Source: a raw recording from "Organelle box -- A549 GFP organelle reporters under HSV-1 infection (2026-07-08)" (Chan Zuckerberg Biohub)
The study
Live A549 human lung adenocarcinoma cells, each well carrying one GFP-tagged organelle marker, are left uninfected or infected with mCherry-tagged herpes simplex virus 1 (HSV-1) at MOI 3 and imaged on a spinning-disk confocal every 3 h.

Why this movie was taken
It is one of 32 infected fields (wells B2, C2) with this marker, collected alongside 18 uninfected fields (A2, D2); it was not chosen for what it shows. Top left: GFP-TOMM20, mitochondrial outer membrane, as a maximum projection that may not span the cells' whole depth. Top right: label-free phase reconstructed from brightfield, one plane. Bottom left: the virus's mCherry, which fills infected cells, one plane. Bottom right: Hoechst (DNA), one plane. There are only 7 frames, at 0, 3, 6, 9, 12, 15 and 18 h after virus was added; cells can move, divide or detach unseen between them. Scale 0.351 µm per pixel. Fluorescence is reduced in size and shown at gamma 0.7 with fixed contrast; the brightest parts can saturate. Bleaching, drift and focus are not corrected. Fields of one well may overlap and are not independent replicates.

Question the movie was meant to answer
What, if anything, happens to the mitochondrial marker, cell shape, viral mCherry signal and nuclei over 18 h after HSV-1 is added, and when?

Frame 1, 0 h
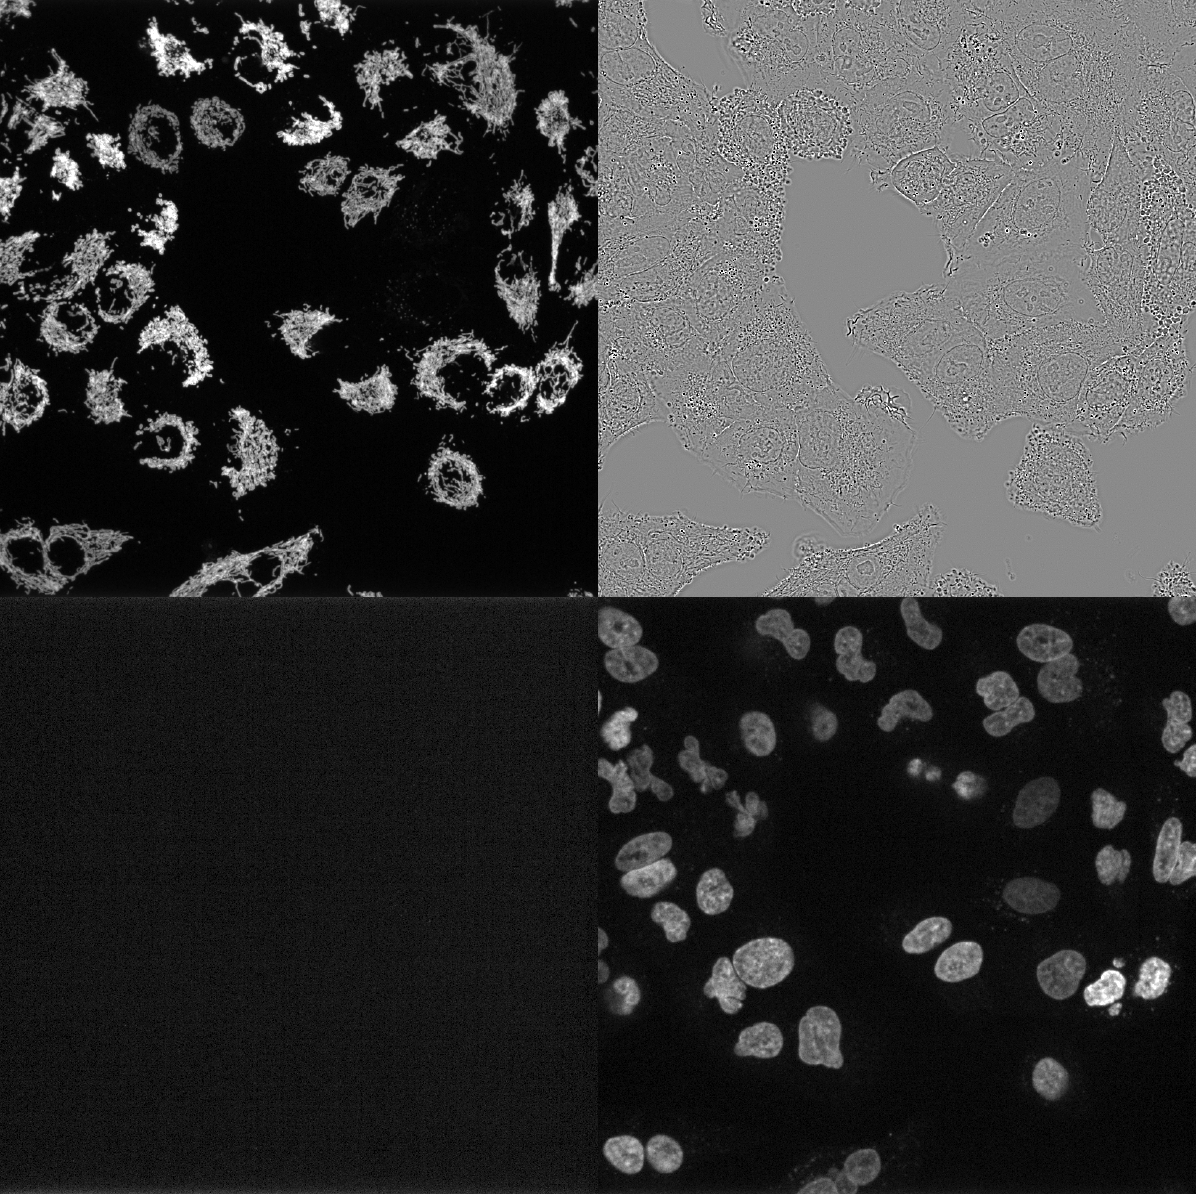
These A549 cells, a lung adenocarcinoma line, form a flat, patchy epithelial sheet. GFP-TOMM20, part of the receptor complex that admits proteins into mitochondria, marks the outer membrane of an organelle that constantly fuses, divides and moves along microtubules. HSV-1 enters, delivers its DNA to the nucleus, and there transcribes genes, copies its genome and assembles capsids. In other work it remodels chromatin and microtubules, shuts off host protein synthesis and can cluster mitochondria around the nucleus. The experiment asks when such changes appear here.

At 0 h no viral product is detectable: mCherry is at background, as expected before viral genes have been expressed. Most cells are well spread, with thin edges bordering cell-free gaps. Their mitochondria already vary, from long filaments in the elongated cells at the lower edge to dense perinuclear rings, crescents and compact clumps elsewhere. Two cells with smooth oval nuclei right of the central gap have almost no GFP, so they probably barely express the tag.

Nuclei also differ: many are oval, others lobed or indented, and a few are broken into pieces or accompanied by small DNA bodies, suggesting faulty divisions or dying cells. Clumped mitochondria and misshapen nuclei therefore cannot by themselves be taken as signs of infection later.

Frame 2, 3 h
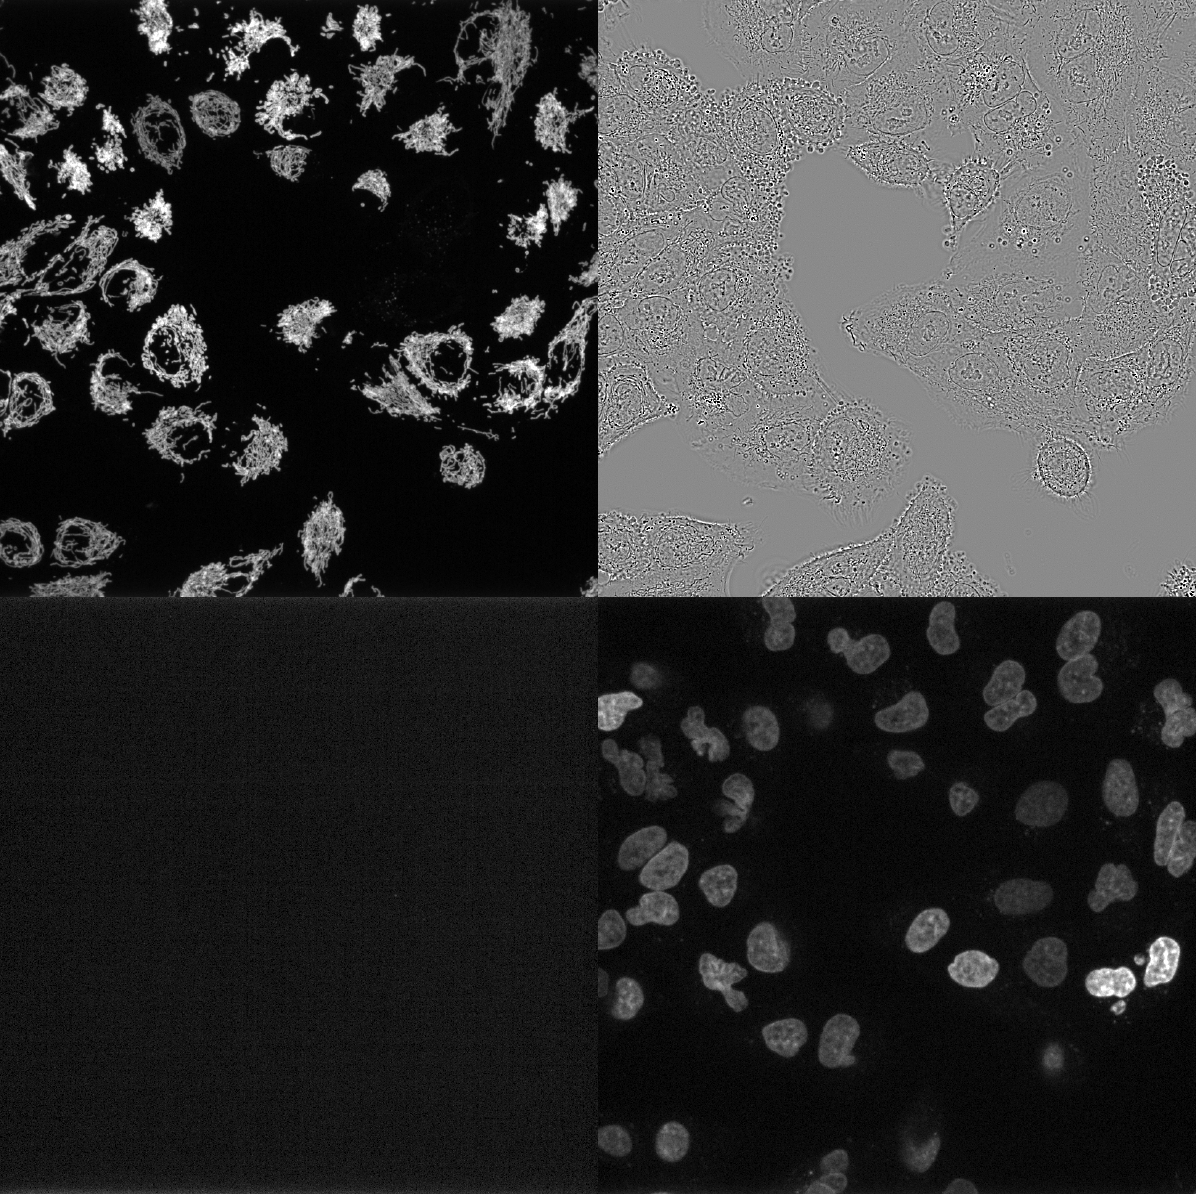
At 3 h the infection is still silent by its reporter: viral mCherry stays at background in every cell. Entry and the first viral transcription could already be under way, because the reporter must be expressed, accumulate and mature before it shows.

The cells go on crawling, and their mitochondria lengthen slightly. Networks open up, such as the thick crescent left of the central gap, now a ring around its nucleus, and free filament ends fall from about 33 to 31 per 100 µm. Two other infected fields shift further the same way, while three uninfected fields barely change, so ordinary remodelling or handling is not the whole explanation; an early effect of the virus or its inoculum is possible. In other work mitochondria in HSV-1-infected cells become longer and more branched (PMC9262197). This is not perinuclear collapse.

The isolated cell at lower right has pulled in its edges and rounded up, its mitochondria compacted but still filamentous. Early infection, weakened adhesion or approaching mitosis are all possible; its blurred nucleus shows no clear mitotic chromosomes.

One correction: the broken-looking nuclei above the gap are now small and intact, so they were probably lobed nuclei cut by the focal plane or daughters finishing division, rather than dying.

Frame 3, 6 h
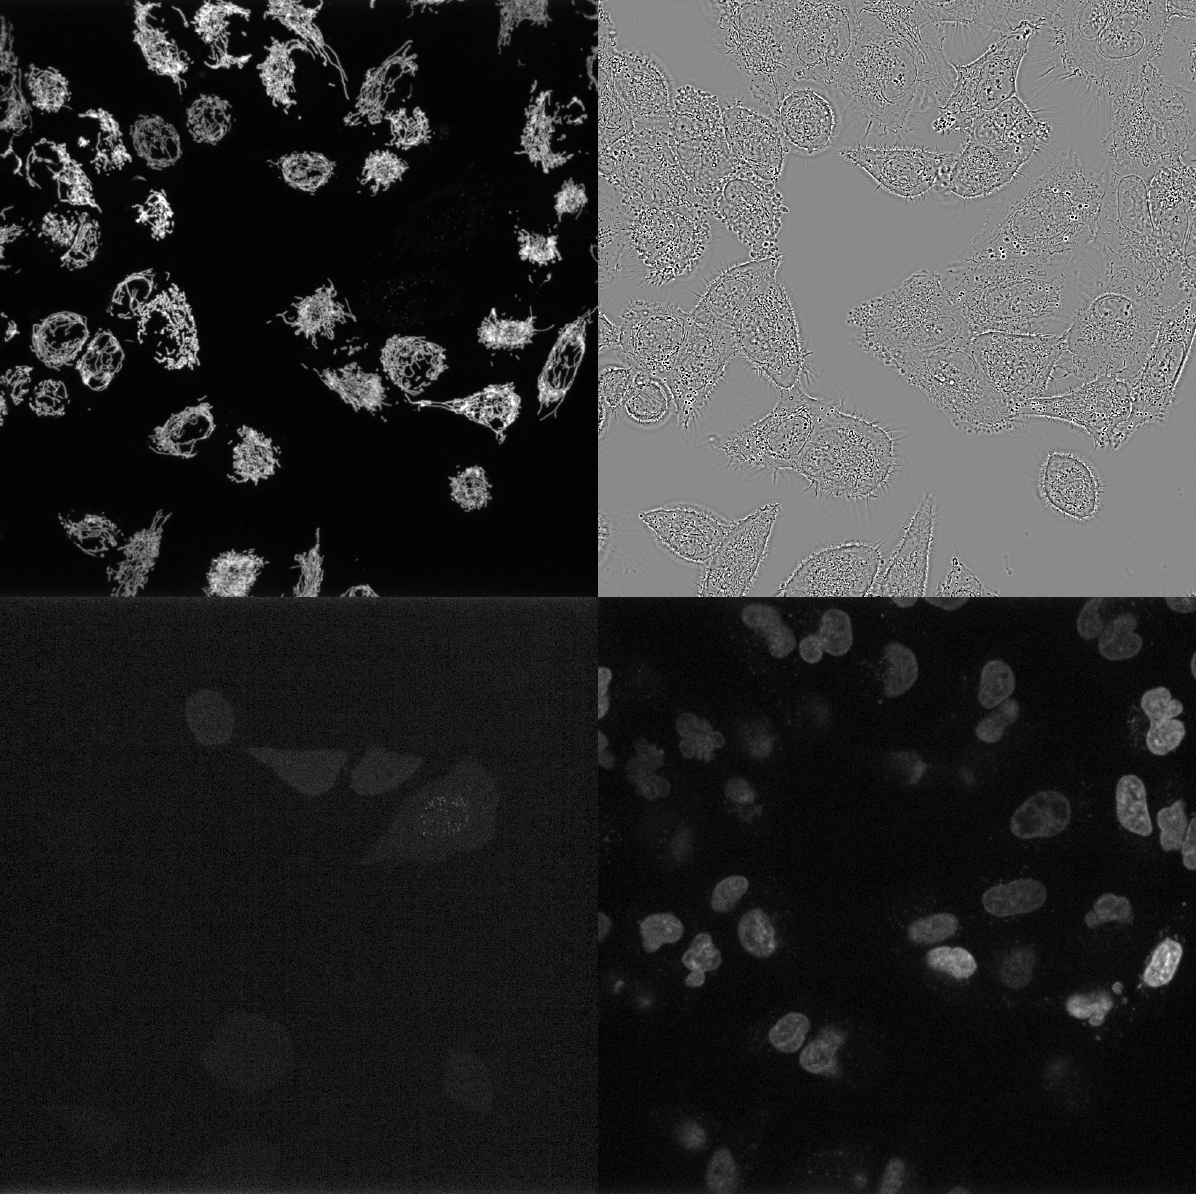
Infection has now produced detectable viral protein in a minority of cells. mCherry fills a rounded cell above the gap, the two neighbouring cells bordering it and the upper GFP-poor cell, and is fainter in the large cell below the gap, the isolated cell and a few cells at the lower edge. Unequal viral dose or speed of early gene expression probably explains the uneven start. The upper GFP-poor cell also has mCherry puncta, all within its nuclear outline, and its DNA has become patchier. Developing replication compartments could do this, but the puncta's identity is unknown.

Many cells, mCherry-positive or not, have pulled in their edges, leaving fine retraction fibres and wider gaps; a rounded far-left pair is still negative. Cells cover about 69% of the field, down from 76%, whereas uninfected fields fill in over the same time. Retraction therefore probably belongs to infection, before the reporter shows. Nuclei blur here but not in uninfected fields, probably as thickening cells lift them out of focus.

Mitochondria are longer overall than at 0 h, but do not track the reporter: positive cells have open baskets or compact clumps, whereas shortened pieces appear in a reporter-negative cell left of the gap.

The isolated cell has not divided and is now positive, favouring early infection over mitosis.

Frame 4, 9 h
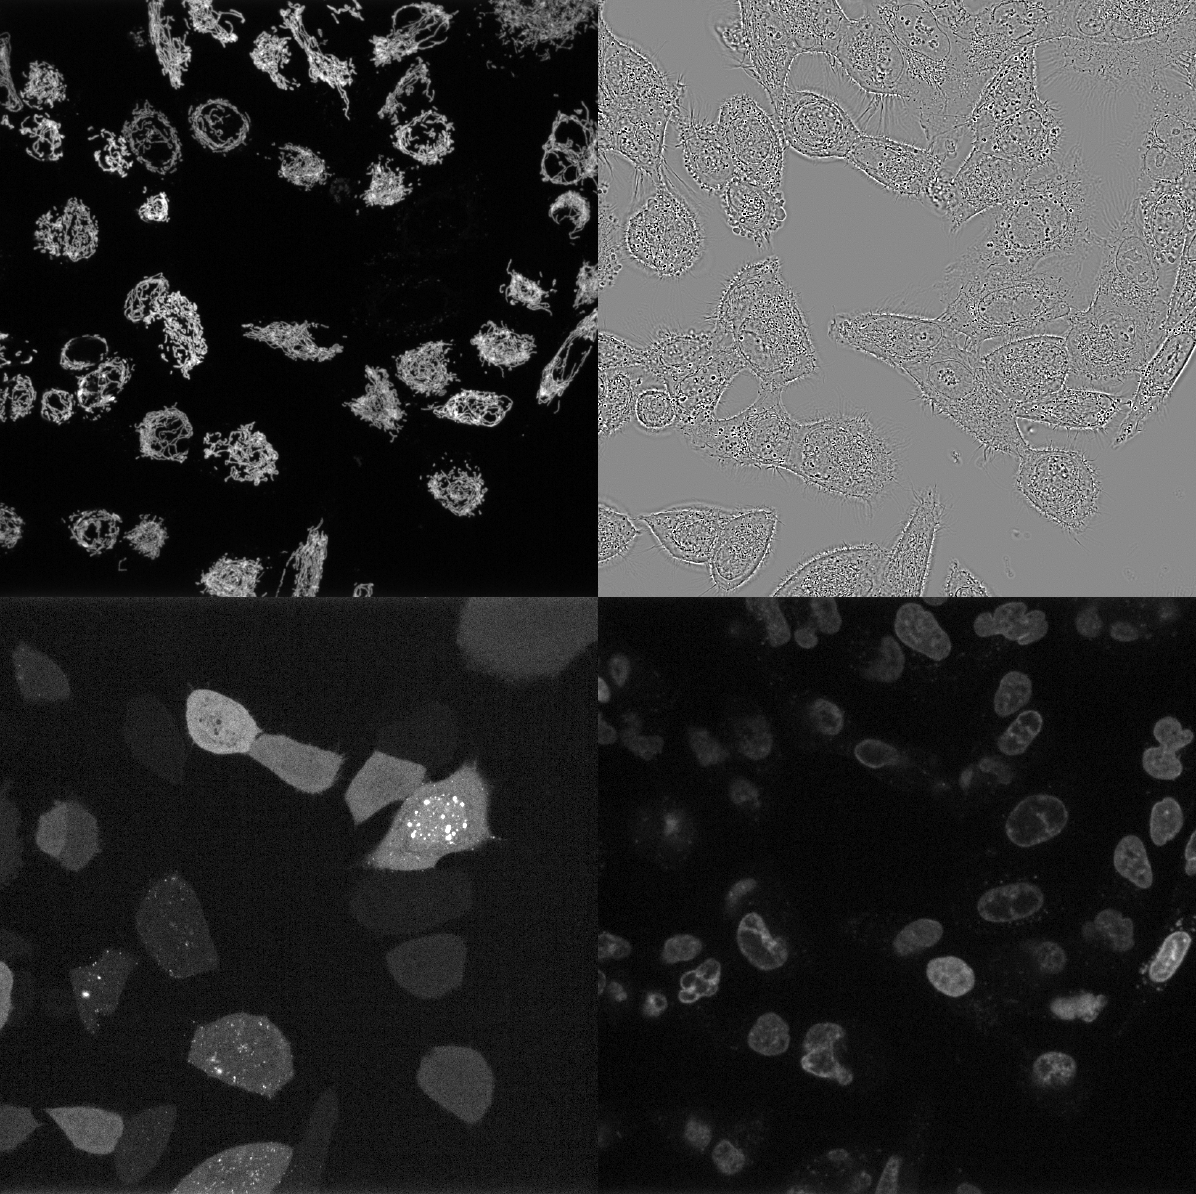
Viral gene expression has accelerated and spread. The first positive cells are much brighter, and about twenty-five cells now carry mCherry. In other work, onset within one exposed population can differ by more than 3 h between cells (PMC5671993), so slower starters probably account for much of this, though local spread is not excluded.

Viral DNA replication is probably now reorganising nuclei. In both GFP-poor cells and several others, host DNA thins inside the nucleus and concentrates in a rim and strands, as expected if replication compartments push chromatin aside. In the upper GFP-poor cell, the puncta have grown into bright bodies up to several µm² in area, and most still lie within the nuclear outline, which favours a nuclear viral structure over lysosomes. Other positive cells have scattered puncta of unknown identity.

Mitochondria still form filament baskets, rings or clumps in positive cells, with no uniform collapse. The cell left of the gap with shortened mitochondria has turned positive, so it may already have been infected at 6 h.

The rounded far-left body proves to be two cells, pressed together with unequal mCherry.

The isolated cell has partly respread and touched a neighbour, and the rounded cell above the gap has also flattened, with a few mCherry-free spaces inside, probably vacuoles. Rounding was reversible in these infected cells.

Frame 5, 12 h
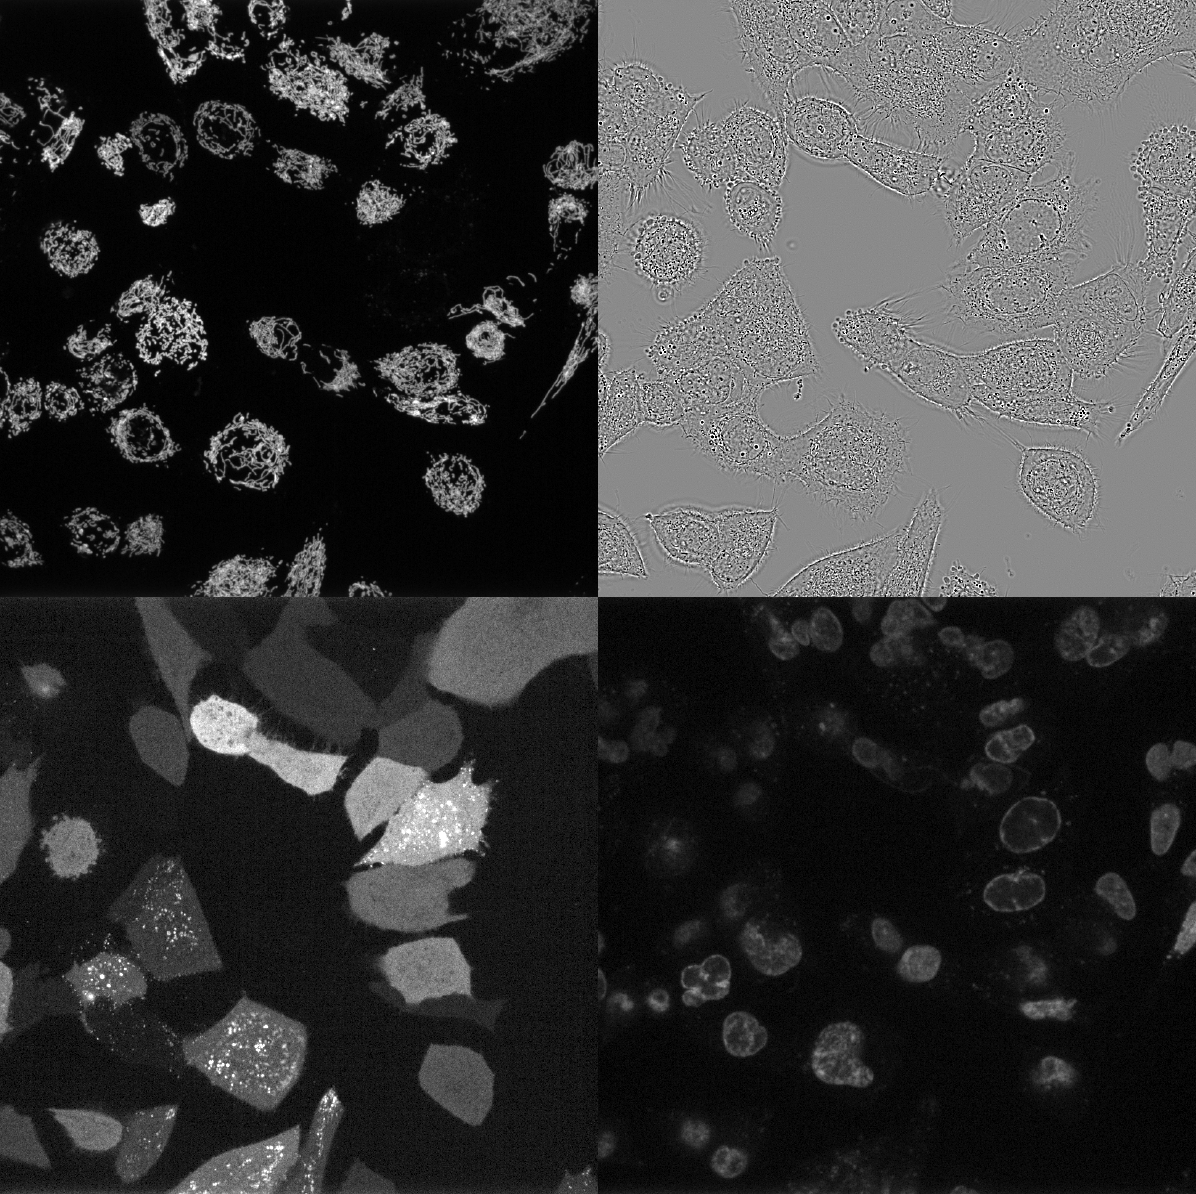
Infection now reaches most of the sheet. mCherry has risen in nearly every earlier positive cell and has appeared in several spread cells along the top, though neighbouring pairs right of and below the gap remain dark, so timing still differs cell by cell.

Viral replication is probably expanding inside nuclei: both GFP-poor nuclei are larger (upper about 309 to 344 µm², lower 255 to 272 µm² in section) and rounder, with DNA reduced to a thin rim and a few strands. A lobed nucleus left of the gap is hollow too, while others left of and below the gap look patchy.

mCherry puncta have multiplied, and in the upper GFP-poor cell they now extend to the cell's tips as well as over the nucleus. Replication compartments alone cannot explain the cytoplasmic ones. Viral material leaving the nucleus or lysosomes holding acid-resistant mCherry are candidates; a nearly unfilled cell left of the gap also has puncta, perhaps from material it took up.

Mitochondria have begun to shorten overall, with free ends rising from about 29 to 33 per 100 µm, as in two other infected fields. The cell left of the gap holds a rounded cluster of short pieces, whereas the cell below keeps a long-filament basket, so individual cells still differ. The rounded far-left pair has blebbed and its two cells now have similar mCherry, but most cells stay spread.

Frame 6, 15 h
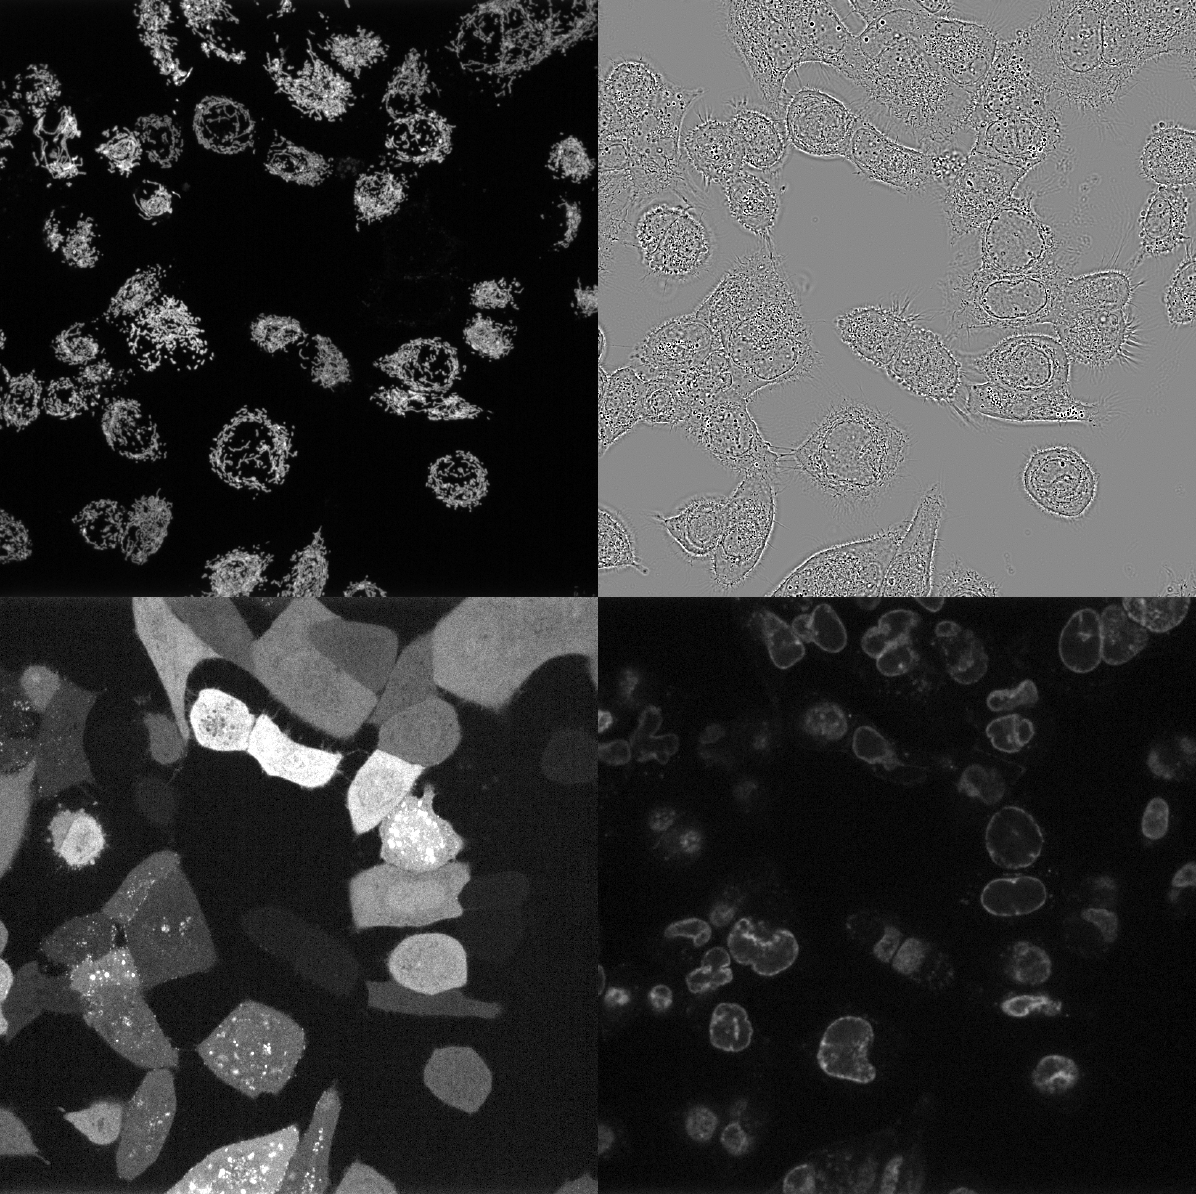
Viral gene expression has reached almost the whole sheet. Cells along the top brighten markedly, and the late pairs right of and below the gap now carry faint mCherry, so infection had delayed rather than spared them.

Hollow nuclei are now common. Nuclei below the gap and along the top have changed from patchy to hollow, with DNA concentrated in a rim, as expected if replication compartments fill the interior. Left of the gap, a large nucleus that had a rim at 9 h but looked patchy at 12 h is hollow again, so the height of this single plane affects the appearance. Many keep their lobed outlines, so margination does not require rounding. Nuclei in uninfected fields at this age remain evenly filled, which supports a viral cause.

The upper GFP-poor cell has retracted its tips, crowding large mCherry bodies into a smaller area. Most other cells remain attached.

Mitochondria go on shortening. Below the gap, the long-filament basket has become a ring of mostly shorter mitochondria, suggesting fission, although the late pairs keep dense networks.

The rounded, blebbed far-left pair again shows unequal mCherry and two nuclei. The same two bodies were distinct at 9 h, so this is a pair of rounded neighbours rather than a recent division.

